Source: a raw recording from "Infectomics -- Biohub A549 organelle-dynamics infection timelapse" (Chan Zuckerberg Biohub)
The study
An archive of live A549 human lung adenocarcinoma cells carrying fluorescent reporters, filmed by correlative label-free and light-sheet microscopy, uninfected or virus-infected. With this marker there are 45 dengue fields (five wells) and 9 uninfected control fields (well A1).

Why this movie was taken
It is one of many routine fields, not chosen for what it shows, and may be uneventful. Cells were given dengue virus at MOI 5. Left panel, fluorescence: green = G3BP1, a cytosolic protein that can gather in stress granules; magenta = pAL40, a viral infection reporter. The record does not say how pAL40 works; from general knowledge, such flavivirus sensors are anchored in the endoplasmic reticulum and move into the nucleus when cut by the viral protease. Right panel: label-free phase of the same field, one plane. 67 frames, 30 min apart, 5 to 38 h after infection (taking the archive's 'hours post perturbation' as the first frame); 0.227 µm per pixel. Fluorescence is a projection that may not span the cells' whole depth, at fixed contrast, gamma 0.7; the brightest parts can saturate. Bleaching, drift and focus are uncorrected. No clock is printed. Fields of one well may overlap.

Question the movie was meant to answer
Do the distributions and brightness of G3BP1 and the infection reporter, and the cells' shape and number, change during dengue exposure, and if so when and in which cells?

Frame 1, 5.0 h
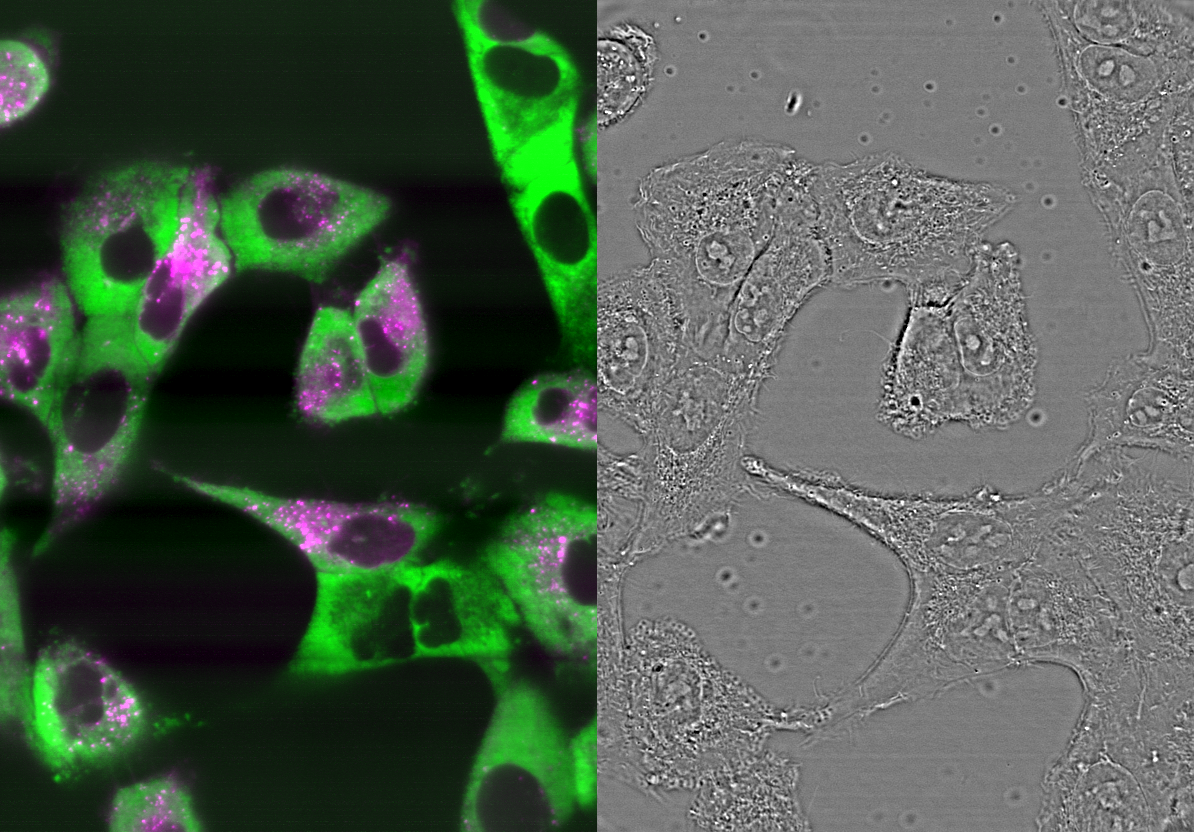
These A549 lung carcinoma cells carry two readouts of how a host cell meets dengue virus. G3BP1 is an RNA-binding protein that normally stays dissolved in the cytosol; when stress stalls translation, it condenses with untranslated mRNA into stress granules. In other work, flaviviruses often limit that response, so a productive infection need not produce granules. Dengue translates and replicates its RNA on endoplasmic reticulum membranes, where its protease cuts the viral polyprotein. If pAL40 works like similar sensors, that protease would also free it to enter the nucleus.

At 5 h, the cells look unstressed and show no clear sign of protease activity. G3BP1 fills the cytosol smoothly and is excluded from nuclei, without convincing granules. Its level varies widely between cells, probably reflecting reporter expression. pAL40 lies mostly in puncta and haze beside dark nuclei; the puncta are probably vesicles or aggregates rather than plain ER. The elongated cell below the central pair has faint nuclear signal, which could be overlying cytoplasm or baseline leakage. The brightest G3BP1 cells show almost no pAL40, so they may be unable to report infection. Most cells are spread and attached, with clear nucleoli and open space to migrate into. Exposure to virus is certain here, but infection of any given cell is not yet shown.

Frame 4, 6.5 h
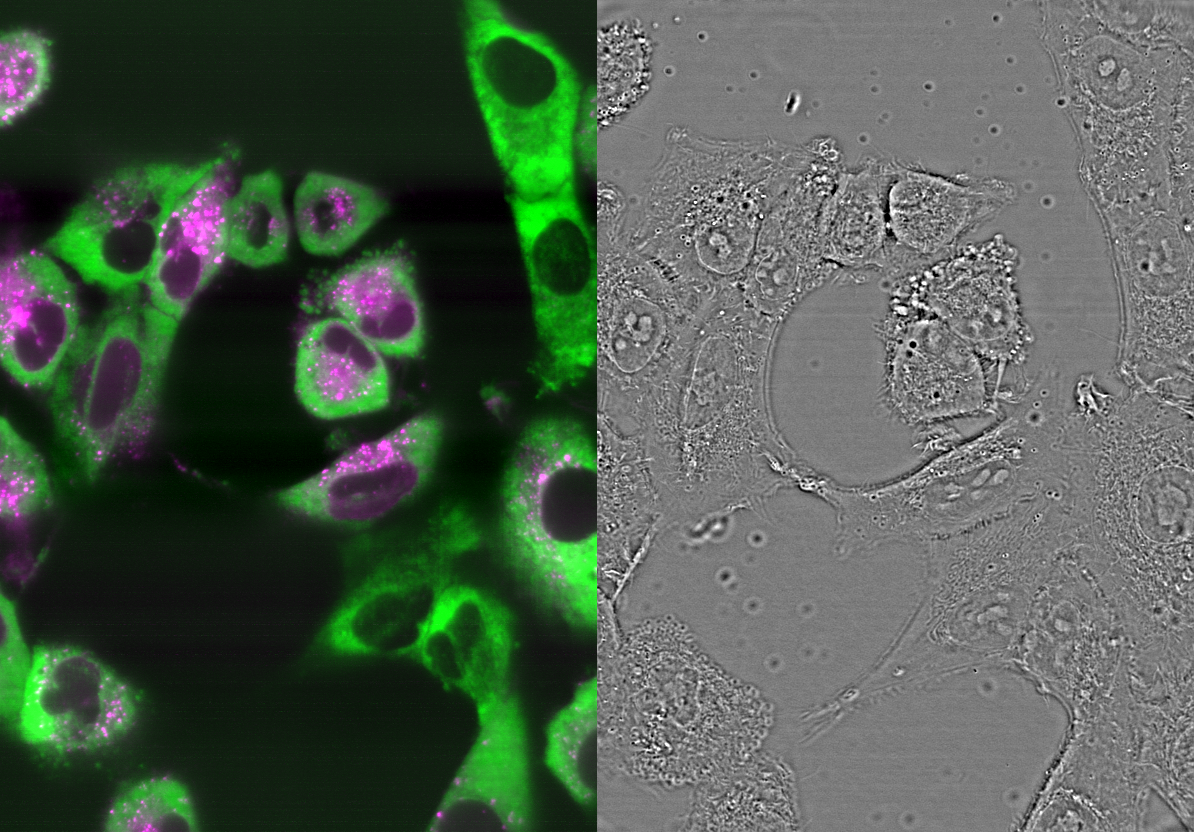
The cell at the right end of the upper cluster has divided, so exposure to dengue has not stopped it from cycling. It was flat at 5.5 h. By 6.0 h it had rounded up, and its G3BP1-free nuclear area had shrunk to a ragged patch, as expected once the nuclear envelope opens and cytosol mixes around condensed chromosomes. By 6.5 h two daughters have small re-formed nuclei that again exclude G3BP1, and both inherited pAL40 puncta.

The neighbours are remodelling their edges. The elongated cell draws in its tail and shortens, then re-extends, and the central pair pushes out blebs, probably through cortical contraction; this alone does not indicate death. G3BP1 remains diffuse, so there is still no stress-granule response.

The lower cell of the left cluster now has faint pAL40 across its nucleus, which was darker at 5 h. Early protease release is possible, but so is overlying cytoplasm or a change in the depth sampled; a sustained rise would favour release.

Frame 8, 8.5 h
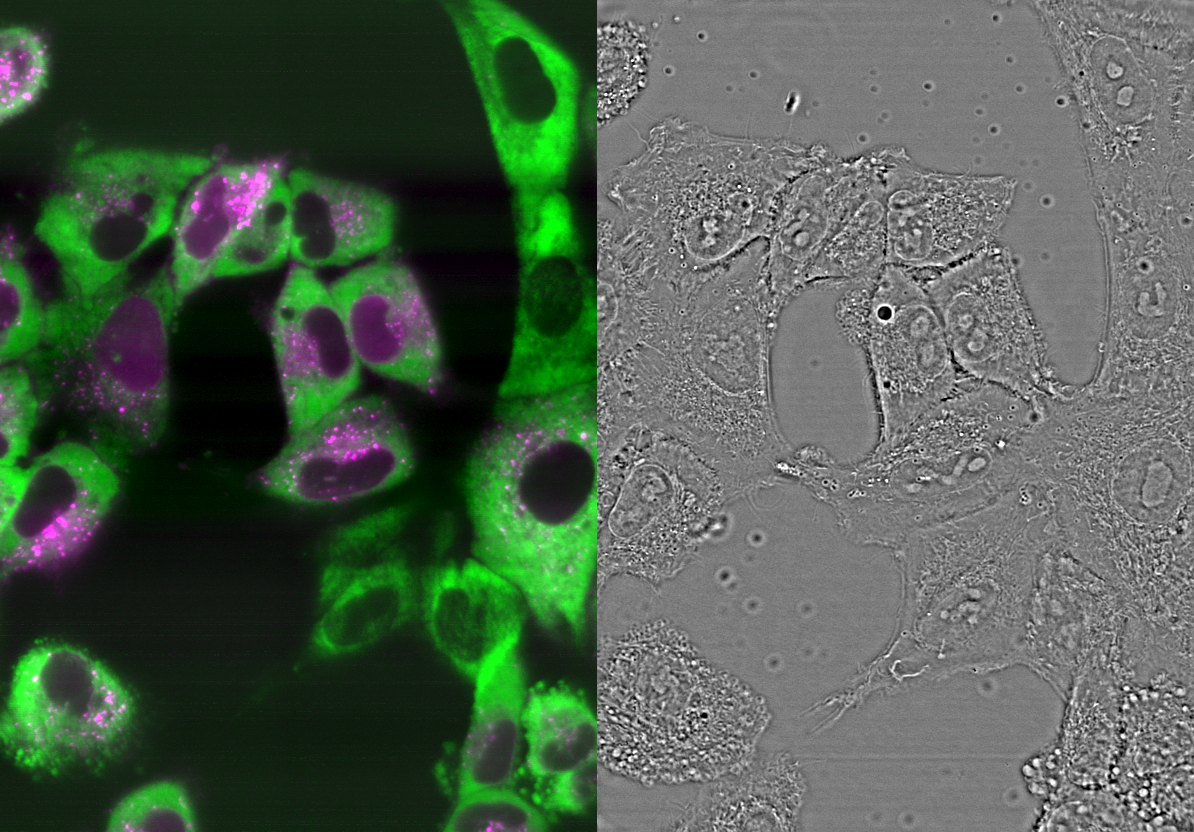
PAL40 is building up in some nuclei, the first sign here that could reflect dengue protease activity. In the lower cell of the left cluster it rises over 2 h into a smooth, sharp-edged fill brighter than most surrounding cytoplasm, making overlying cytoplasm a weaker explanation than at 6.5 h. The right cell of the central pair follows: its nucleus brightens while its puncta fade, suggesting redistribution. The upper-left neighbour's nucleus stays dark, so this is not a field-wide brightness change. The timing fits dengue: a similar ER-anchored reporter in U2OS cells began moving into nuclei about 8 h after infection and did not in mock-infected cells (PMC9640912). The signal is still weak, so leakage or cell flattening could contribute.

The central pair stops blebbing, spreads and joins the neighbours above and below, confirming those blebs were not a death response. At the lower right, a G3BP1-rich cell contracts, loses its nuclear outline by 7.5 h, then becomes two nucleated bodies joined by a waist, so it probably divided; blebs there at 8.5 h fit daughters re-spreading. G3BP1 remains diffuse, without stress granules, even in the cells with nuclear pAL40.

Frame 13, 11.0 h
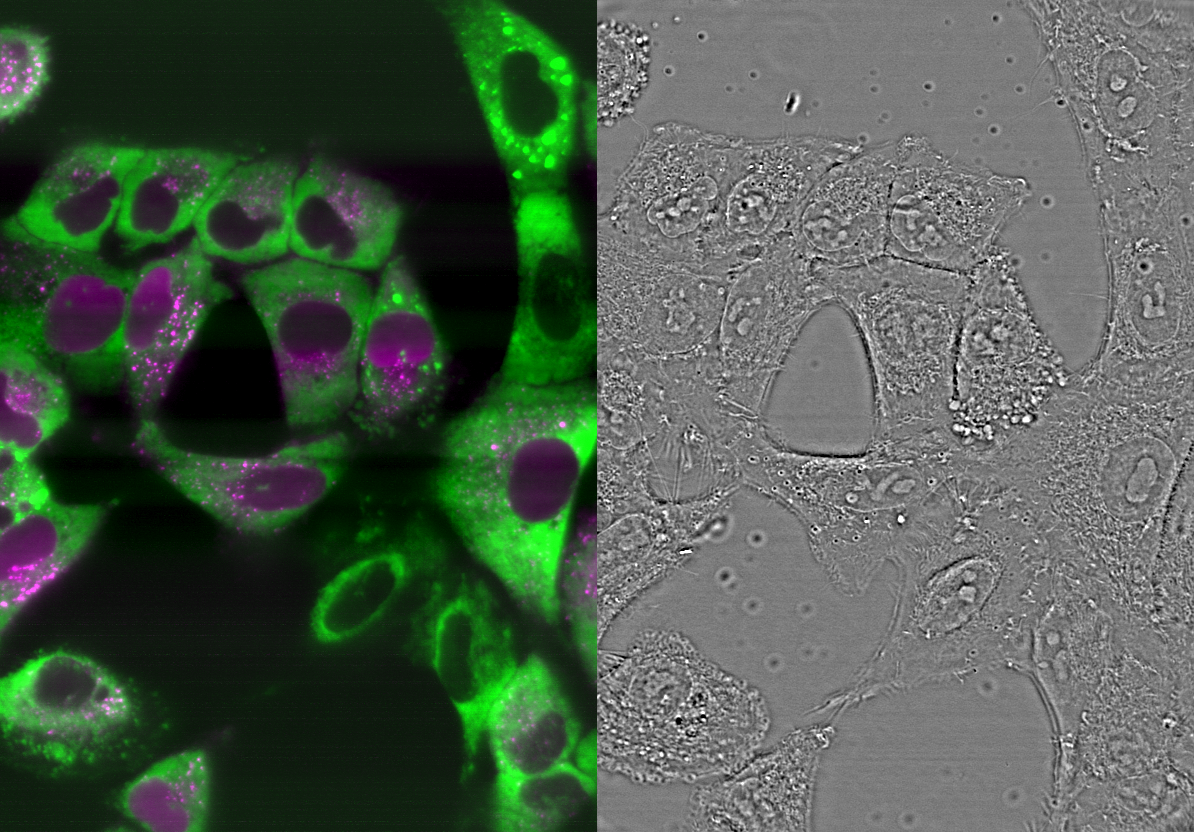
Some cells are now condensing G3BP1 into bright foci, probably stress granules formed as translation stalls. The right cell of the central pair shows them by 9.5 h, one and a half hours or so after its nucleus brightened with pAL40. Its foci then become fewer, with a large one at 10.5 h, suggesting fusion or partial dissolution, while its margin blebs. The G3BP1-rich cell at the upper right is largely smooth until 10.5 h, then has many large droplets around its nucleus by 11 h. With almost no pAL40, its infection status is unknown. The lower cell of the left cluster has strong nuclear pAL40 but no granules, so the two signals are not tightly coupled.

Nuclear pAL40 persists there and appears or strengthens in the elongated cell and, faintly, the large right-hand cell, favouring protease release over flicker. The upper-left neighbour divides, rounded at 9.5 h and two daughters by 10 h. Their nuclei re-form dark, so mitosis alone did not load pAL40 into nuclei.

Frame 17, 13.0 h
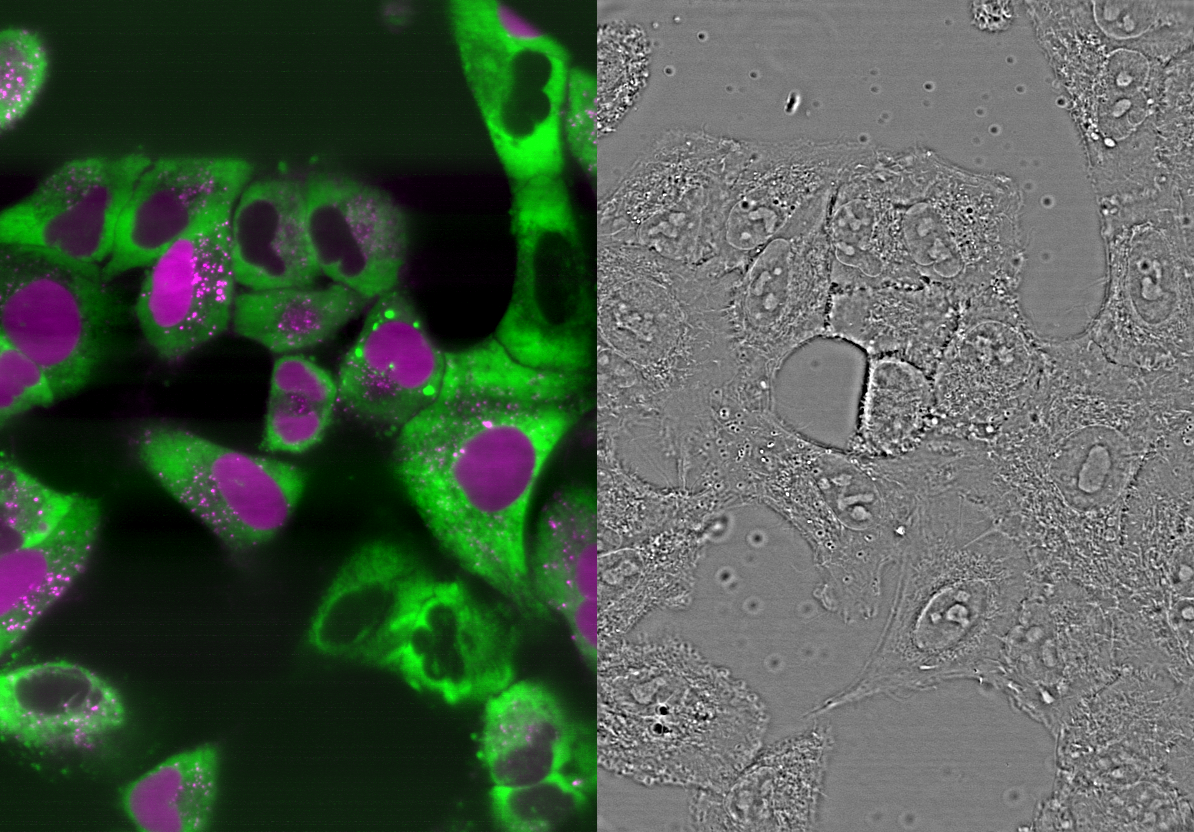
The left cell of the central pair attempts mitosis but appears to divide its nuclei unequally. It rounds by 11.5 h, when G3BP1 and pAL40 mix throughout the cell, then becomes two bodies by 12 h. The lower, compact body has pAL40 in what resolve into two nuclear bodies by 12.5 h. The upper one re-spreads with a cluster of puncta but no clear nucleus in either G3BP1 or phase, so it is probably anucleate. Misplaced cytokinesis would explain this; a viral cause is not shown. pAL40 returning to these nuclei fits a soluble, importable fragment.

G3BP1 condensation is reversible: the upper-right cell loses most foci by 12.5 h and is smooth by 13 h, as if translation recovered. The right cell of the central pair instead keeps a few large foci while nuclear pAL40 persists.

Nuclear pAL40 strengthens in the elongated cell, the large right-hand cell and, most strongly, the cell left of the central gap, consistent with accumulating protease product. Much of the upper row stays dim, arguing against a field-wide brightness shift.

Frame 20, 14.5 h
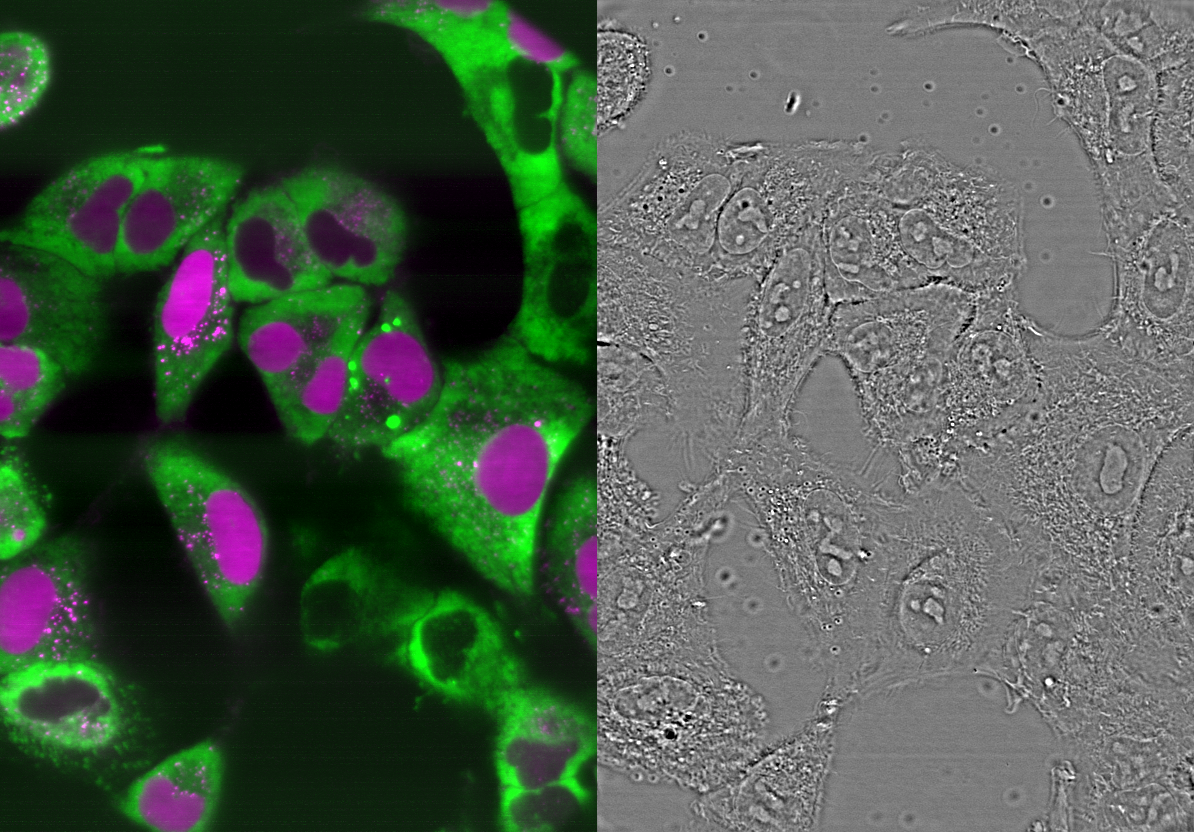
The failed division now appears to be undoing itself. The probably anucleate upper fragment and the two-nucleus body below stay distinct through 14.0 h, but by 14.5 h their border is gone and one continuous G3BP1-filled cytosol surrounds both nuclei, with the fragment's pAL40 puncta beside them. Fusion through a cytoplasmic bridge that never fully sealed is the likely explanation, leaving a binucleate cell; one body sliding over the other is less likely. Both nuclei keep pAL40.

The right cell of the central pair still holds several large G3BP1 foci, about five hours after they appeared. They shift position without dispersing, unlike the upper-right cell's transient foci, which have not returned. Its translation may remain stalled, or these may be slow-dissolving condensates.

Nuclear pAL40 strengthens in the elongated cell and now modestly in both daughters of the upper-left neighbour, whose nuclei re-formed dark at 10 h. The pair to their right stays dark, so the signal is spreading cell by cell, consistent with asynchronous infection.

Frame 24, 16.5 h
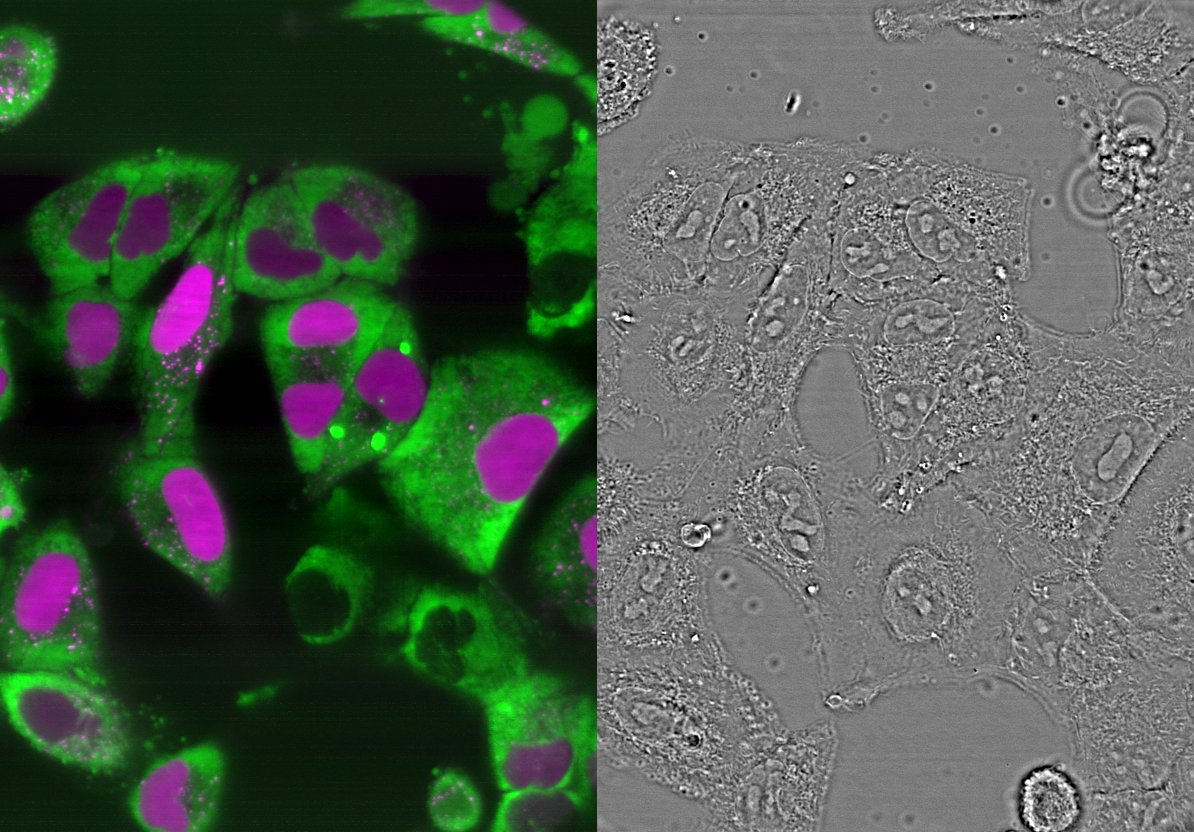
The G3BP1-rich upper-right cell that had cleared its granules by 13 h now dies. It begins blebbing by 15.0 h, contracts into a grape-like cluster by 15.5 h, then swells into pale, clear-looking balloons by 16.5 h. That sequence suggests apoptosis-like contraction followed by membrane failure, although no death marker confirms it. Smooth G3BP1 at 13 h was therefore not lasting recovery. With almost no pAL40, its infection status is unknown, so dengue cannot be blamed directly.

In the right cell of the central pair, G3BP1 foci coalesce: two neighbours above the nucleus become one by 16.0 h, and two below do so by 16.5 h. This favours long-lived, liquid-like condensates over continuing new assembly.

The lower cell of the left cluster, whose nucleus was the first to fill with pAL40, divides: at 15.0 h two chromosome sets lie apart in a cytoplasm where pAL40 has mixed, and by 15.5 h a daughter nucleus is refilled, again consistent with rapid import. The upper pair's previously dark nuclei gain pAL40 gradually, as does a lower-left nucleus, while G3BP1-rich cells below the centre stay dark. The binucleate cell keeps its shared cytosol, supporting fusion.

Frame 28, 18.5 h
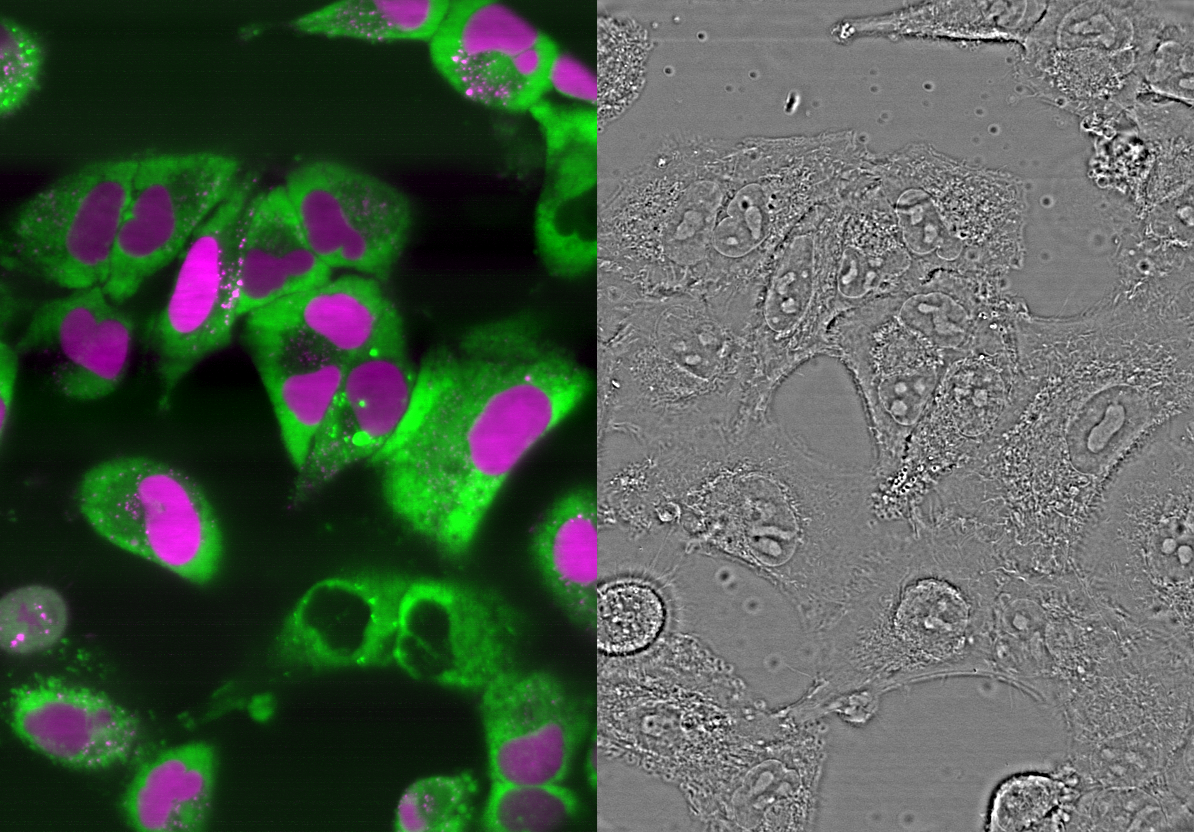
The right cell of the central pair is again remodelling its G3BP1 condensates. Beside its lower-left large focus, small ones appear at 17.5 h and multiply by 18.0 h. By 18.5 h that large focus is gone, leaving a scatter of small foci, while the lower-right one persists. It may be breaking up, or new granules may be forming as it dissolves; this weakens my 16.5 h view that simple coalescence dominates. Among the G3BP1-rich cells below the centre, the left one gains tiny perinuclear foci at 18.5 h, possibly early granules, though its nucleus remains without pAL40.

Cells with nuclear pAL40 still appear to enter mitosis. One at the left edge contracts at 18.0 h as its pAL40 spreads into the cytoplasm, then rounds by 18.5 h with both reporters mixed, probably after nuclear-envelope breakdown. The rounded cell at the bottom has a pAL40-filled nucleus by 17.5 h, but it stays rounded and blebs along one side, with no second daughter in view. It could be leaving mitosis; a stressed, poorly attached cell is as likely. The dead cell's balloons collapse, supporting membrane failure.

